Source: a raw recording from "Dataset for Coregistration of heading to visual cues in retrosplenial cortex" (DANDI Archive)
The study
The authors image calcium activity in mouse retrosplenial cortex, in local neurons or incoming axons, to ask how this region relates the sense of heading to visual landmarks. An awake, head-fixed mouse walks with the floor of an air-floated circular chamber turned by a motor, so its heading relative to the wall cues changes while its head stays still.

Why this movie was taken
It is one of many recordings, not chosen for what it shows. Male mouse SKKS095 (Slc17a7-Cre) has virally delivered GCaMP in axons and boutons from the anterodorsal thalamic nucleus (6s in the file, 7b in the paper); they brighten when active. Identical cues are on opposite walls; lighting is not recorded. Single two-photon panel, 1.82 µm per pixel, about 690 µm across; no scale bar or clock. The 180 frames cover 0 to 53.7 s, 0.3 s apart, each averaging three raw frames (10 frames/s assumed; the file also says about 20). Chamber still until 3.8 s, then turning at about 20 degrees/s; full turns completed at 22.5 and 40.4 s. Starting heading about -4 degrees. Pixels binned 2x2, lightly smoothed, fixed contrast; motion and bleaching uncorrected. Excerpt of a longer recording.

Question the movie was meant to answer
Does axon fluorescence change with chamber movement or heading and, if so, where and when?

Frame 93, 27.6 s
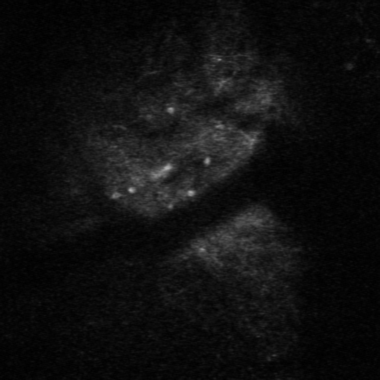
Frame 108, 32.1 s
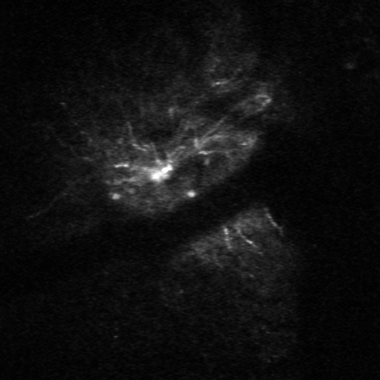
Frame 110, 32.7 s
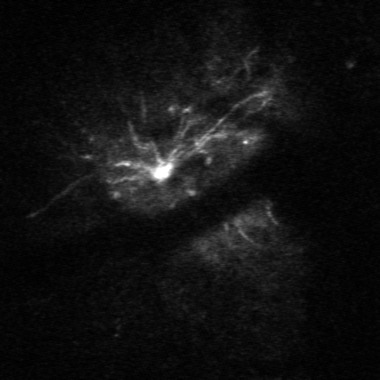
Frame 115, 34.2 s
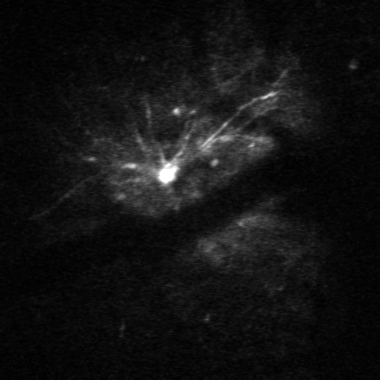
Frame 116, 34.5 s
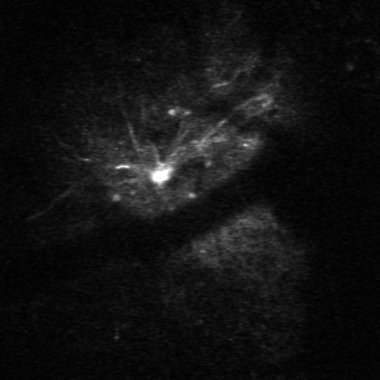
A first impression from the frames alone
A neuron-like arbor with smooth, converging branches dominates a recording meant to show thalamic axons. Seen: from 31.5 s the streak flares, and by 32.7-33.6 s several smooth, tapering branches, some over 200 µm long, meet a thick saturated hub. Known: thalamic axons in cortex are usually thin and beaded, without thick branches converging on a trunk. Inference: some retrosplenial neurons express the indicator, by retrograde uptake, transneuronal spread or stray virus. The brightest 'axon' signals would then be postsynaptic, which matters for any heading tuning drawn from them. The branches fan mostly away from the band, as in a tuft seen from above, though tissue under the vessel may be hidden.

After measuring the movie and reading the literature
Local neurons likely glow in 'thalamic axon' recordings
In a brain recording meant to show only fibres arriving from the thalamus, a tree of branches joined at one hub lights up at once, and two recordings from another mouse show what look like glowing cell bodies, so some local cortical neurons very probably carry the indicator too, although no depth scan or tissue section was available to prove it.

The deciding tests, a depth stack, histology and the authors' ROI masks, could not be run. What follows is morphology and timing.

The movie is labelled as axons from the anterodorsal thalamus. At 31.5-34.5 s one bright streak beside the vessel flares and the branches joined to it light up within about two frames. The two longest run 247 and 223 µm to the hub. One connected object holds 87% of the brightening. Hub-linked branches correlate at 0.91-0.98, above all 488 control patches, and surrounding mesh barely rises. Fragments below the vessel stay within the control range and are not claimed.

Processing is unlikely to be the source. Averaging three frames, 2x2 binning and light smoothing could blur beads and merge close fibres, so smoothness is uncertain, but they cannot make 220 µm branches converge. Fixed contrast saturates the hub and hides its shape. This is an excerpt: 2.5 turns cannot settle heading tuning. A 5.8 px jump falls at frame 115, after onset.

'Dominates' holds for those seconds; the arbor gives 19% of positive change overall. A different branch set is active near the same hub later, so at least two structures overlap.

The best reading, at about 88%, is dendrites of local retrosplenial neurons. Convergence and synchrony match apical tufts (r = 0.92 in PMC6974354). Thick branching processes are visible in all four other ADN movies, which are three fields from two mice. Cell-body-like objects were identified by eye in two of those four, both from mouse SKKS094. Elongated co-active objects occur in 15-34 of 55 windows in the five ADN movies and in none of 55 in the soma movie, but that count includes axons. Three measurements did not help: beading overlaps between smooth and beaded fibres, width is uninformative, and automatic soma counting flags spots everywhere.

The cause is untested. Retrosplenial neurons project to this thalamic nucleus, and some AAV serotypes label inputs while others do not. The documents disagree: wild-type mice, a Flex virus in Emx1-Cre mice, or Slc17a7-Cre with GCaMP6s.

The passages read do not mention local labelling. ROIs were checked by hand, and all but one of any group correlated above 0.5 were excluded, so the published curves may be little affected. The nearest known result is serotype-dependent retrograde labelling (PMC11576142). Only its probable presence in this dataset is new.

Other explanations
1. One thalamic axon with a thick trunk that branches: ADN axons do arborise in RSC L1a (PMC8233040) and my smoothness measure is coarse; against, many branches meet at one hub, and soma-like objects occur in another mouse. About 6%.
2. Separate axons crossing by chance with shared drive: the later dissociation shows overlap of at least two structures; against, one connected object, onsets within 2 frames, correlations above every control patch. About 3%.
3. Motion or focus shift: a 5.8 px jump at frame 115 is real, but onset precedes it, shifts are small at frames 106-110, and mesh rises only 0.7. About 1%; axial shift itself was not measured.
4. Glia: Syn promoter is neuronal and 220-250 µm processes are too long (established knowledge). About 1%.
5. Processing: see full report. Under 1% for the branch pattern; saturation does distort the hub, and some rings in 586 and 583 difference images are saturation artefacts, not nuclei.

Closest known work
Nearest: PMC11576142 (opened): AAV-hSyn-GFP serotypes; AAV1 and AAV5 labelled inputs retrogradely from inferior colliculus, AAV8 and 9 did not. Same kind of off-target labelling; different circuit, no imaging in vivo. What is left as new is only that it seems to be present in this public axon dataset.
PMC6974354 (opened): single layer 5 tufts, branch r = 0.92; same signal, intended target.
PMC12014379 (opened): AD-projecting RSC neurons labelled with rAAV2-retro; gives the substrate with an engineered virus.
PMC10504749 (opened): AAV1 transneuronal labelling, with scAAV1-CAG much stronger than hSyn, which counts against that route here.
PMC8233040 (opened): ADAV axons overlap LR apical dendrites in L1a of granular RSC; this dataset targets dysgranular RSC.
PMC10082791 (opened): source; treats signals as axons.
PMC10932540 (not opened): abstract only, ADn and RSC tetrode recording.

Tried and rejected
Beading index: fails its own control. Process width: not discriminating. Automatic soma count: flags 8-21 spots in all ADN movies, not specific. Rings as nuclei: several are saturation artefacts. Correlation as proof that below-band fragments belong to the arbor: within control range. Spread direction: not resolvable at 0.3 s. Heading locking: none over 2.5 turns. My first report said neighbouring mesh does not brighten without a test; a check now measures it. It also gave soma size as 12-15 µm; the measured value is about 10-12 µm. Searches for reports of local dendrites contaminating thalamic axon imaging found none, titles and abstracts only. Slc17a7 expression in ADN: nothing usable.

